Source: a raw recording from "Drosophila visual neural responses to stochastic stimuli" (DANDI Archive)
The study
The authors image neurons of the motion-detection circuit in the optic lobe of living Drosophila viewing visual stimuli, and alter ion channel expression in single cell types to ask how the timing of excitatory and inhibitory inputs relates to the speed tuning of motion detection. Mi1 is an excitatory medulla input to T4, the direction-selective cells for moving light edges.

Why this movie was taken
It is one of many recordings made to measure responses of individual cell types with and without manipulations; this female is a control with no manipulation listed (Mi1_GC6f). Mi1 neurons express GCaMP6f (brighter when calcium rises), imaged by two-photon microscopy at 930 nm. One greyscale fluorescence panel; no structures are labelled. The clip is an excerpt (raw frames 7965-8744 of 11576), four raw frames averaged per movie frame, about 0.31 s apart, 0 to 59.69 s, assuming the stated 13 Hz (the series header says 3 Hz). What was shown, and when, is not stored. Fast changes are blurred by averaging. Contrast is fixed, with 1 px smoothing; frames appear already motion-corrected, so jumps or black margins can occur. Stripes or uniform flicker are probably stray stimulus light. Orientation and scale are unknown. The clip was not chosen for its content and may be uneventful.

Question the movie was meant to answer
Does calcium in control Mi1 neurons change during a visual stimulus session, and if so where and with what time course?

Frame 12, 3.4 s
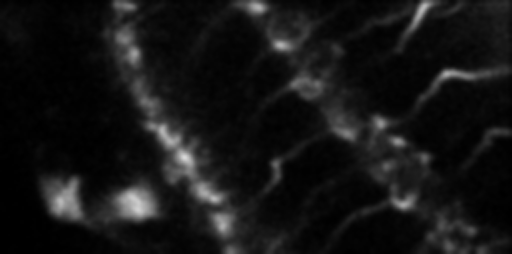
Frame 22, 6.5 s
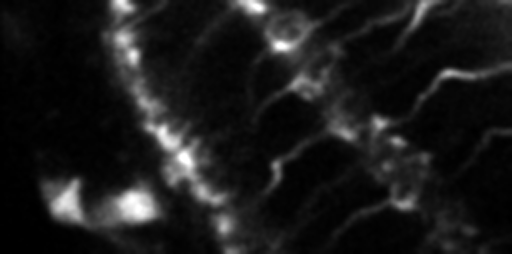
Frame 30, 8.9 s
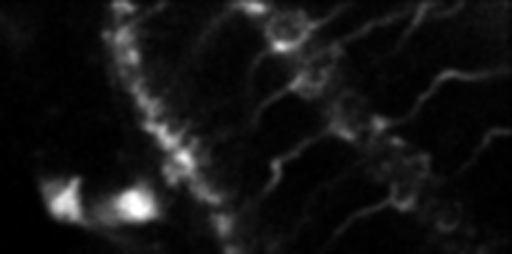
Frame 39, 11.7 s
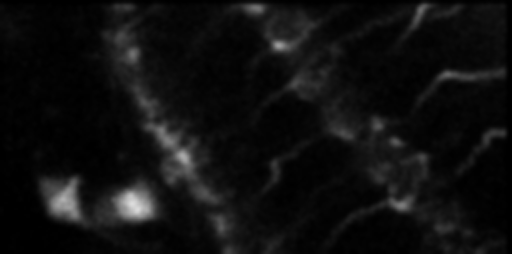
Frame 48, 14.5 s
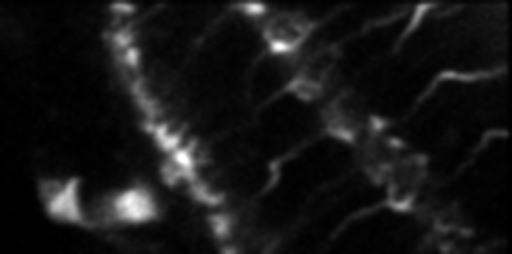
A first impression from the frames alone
One column group leads the others in every cycle, both rising and falling early. In the frames, these arbors and their neurite brighten while the rest are low or falling (about 2.5-3.4, 11, 21-23, 31, 41.5 and 52 s). They fade while the rest are still high (6.5, 36.3, 48.0 and 59.4 s). Uniform gain cannot produce opposite changes. Mi1 is a columnar cell, so different local light input is the simplest inference. Other possibilities are faster adaptation, stronger surround inhibition, or stimulus-locked tilt. The background does not explain a lead of seconds, which far exceeds Mi1's known response delay.

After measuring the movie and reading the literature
Edge columns in one fly peak early
In one control fly, a small edge patch of Mi1 visual neurons peaks about 2.6 seconds earlier in a 10-second cycle than its neighbours in 6 of 6 cycles, although its fast flickers are not ahead of theirs; the cause is untested and none of 5 other flies clearly showed it.

First, what could not be tested: what the fly saw, where each cell looks, and whether the tissue moved in depth. The source paper could not be opened. The cause is therefore inference, and the finding belongs to one patch of arbors, with its neurite, in one fly.

Mi1 is a columnar neuron, each cell serving one point of the visual field. Nearly all arbors here brighten and dim together every 10.0 s. The other five movies fit best at 9.9-10.5 s, but only one strongly, so a stimulus schedule is likely but unproven.

Seen: the lowest arbors of the looser band peak 2.64 s [2.47, 2.77] before the compact band, in 6/6 cycles. Their neurite does so in 5/6; its first cycle has no clear sign. These arbors are brighter early than late in 6/6 cycles, the band and upper ring in 0/6. Pixels picked blind in half the movie keep the early phase in the other half. By peak time, cycle 5 shows only a 0.3 s difference. A second small patch inside the looser band also leads, by 1.91 s.

'Lead' is not the best word. Fast flickers coincide at zero lag, also after background, soma and shift signals are removed. The slow part differs: here it rises before the others and fades while most of them are high. I had also claimed a shared upward step at 3 s; beyond the preceding rise it is present in only 3/6 cycles here and is withdrawn.

Movement is the main threat. Vertical soma shift follows the cycle and correlates with the slow signal of the early arbors (r 0.56) but not the band (0.08). Removing in-plane shifts leaves 2.73 s [2.17, 2.95], and frames matched for position keep the contrast (1.49 against 0.68 for the band). Removing soma-based depth proxies leaves the lead undetermined, 1.21 s [-1.18, 3.32], but those proxies carry 84% of the band's own signal. A tilt remains possible.

Four-frame averaging (0.31 s) and 1 px smoothing are too small to make a 2.6 s difference, and scan aliasing would follow image rows, which it does not. Earlier motion correction could leave local residue. The excerpt is 60 s of about 890 s, so persistence is unknown.

Different local light or surround suppression is my best guess (about 50%); tilt and adaptation are about 20% each. No other movie repeated it (0/5). Mi1's transient and slower components are known (PMC13211874); only their opposition between neighbouring columns is left, and differing views would explain it.

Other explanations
1) Stronger adaptation or a higher-pass response to the same input: adding the derivative of the band trace raises r2 from 0.05 to 0.44 for B_5low, 0.01 to 0.25 for N_low. Against: B_5low begins to rise before 2.8 s in 6/6 cycles while the band falls in 5/6, and most variance is left. About 20%. 2) Cycle-locked tilt or focus change. For: vertical soma shift follows the cycle (+0.4 to -0.3 displayed px) and correlates with slow B_5low (r 0.56; band 0.08); global shift r 0.42 (band 0.54). With soma-based axial proxies regressed out the lead is undetermined: 1.21 s [-1.18, 3.32]. That test is weak, as those proxies explain 84% of the band's own signal. Against: regressing in-plane shifts leaves 2.73 s [2.17, 2.95], though 1.0 and 1.5 s in cycles 4 and 6; matched frames keep the effect; B_5low's own vertical shift is unrelated to its brightness (r -0.04); its pattern is kept (r 0.995). About 22%. 3) Slowly moving light gradient plus full-field flicker: not excluded; about 6%. 4) Stray light or dimness: background 0.003 vs 0.095 and 0.051, and the dim neurite n_350 (0.064) has an ordinary phase of 6.95 s. About 2%.

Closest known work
Nearest, PMC13211874 (opened): Mi1 GCaMP6f gives a transient then a plateau to full-field light; its receptive field has a fast ON and a slow OFF part; silencing C2 raises the peak, which then slowly declines. Same: cell, indicator, transient and slow parts. Left as new: neighbouring columns of one fly with opposed slow parts under a common cycle, seen in one fly. PMC6823504 (opened): Mi1 under full-field stochastic flicker at about 13 Hz; voltage and glutamate, no slow column differences in passages read. PMC8967382 (opened): L1, the main Mi1 input, carries transient contrast and sustained luminance signals; cites Matulis 2020 (not opened) for Mi1 contrast adaptation. PMC8371135: abstract only, OFF pathway.

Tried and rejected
My earlier claim of a shared onset step in B_5low: withdrawn. After extrapolating the preceding rise it is positive in only 3/6 cycles (B_ring4, band and ring 6/6). Pure 2-3 s delay: fast signals have lag 0. Whole-field gain: opposite slow slopes. The fast signal also correlates with the background region (r 0.59) and weakly with shift (0.24), but survives their removal. Saturation: at most 0.23% of pixels in sampled frames. Flicker aliasing by the raster scan would give one phase per image row; A_lowest shares rows with B_5low but peaks at 6.70 vs 4.52 s. Repeats in rec_15982542 and rec_15982988: failed held-out selection.

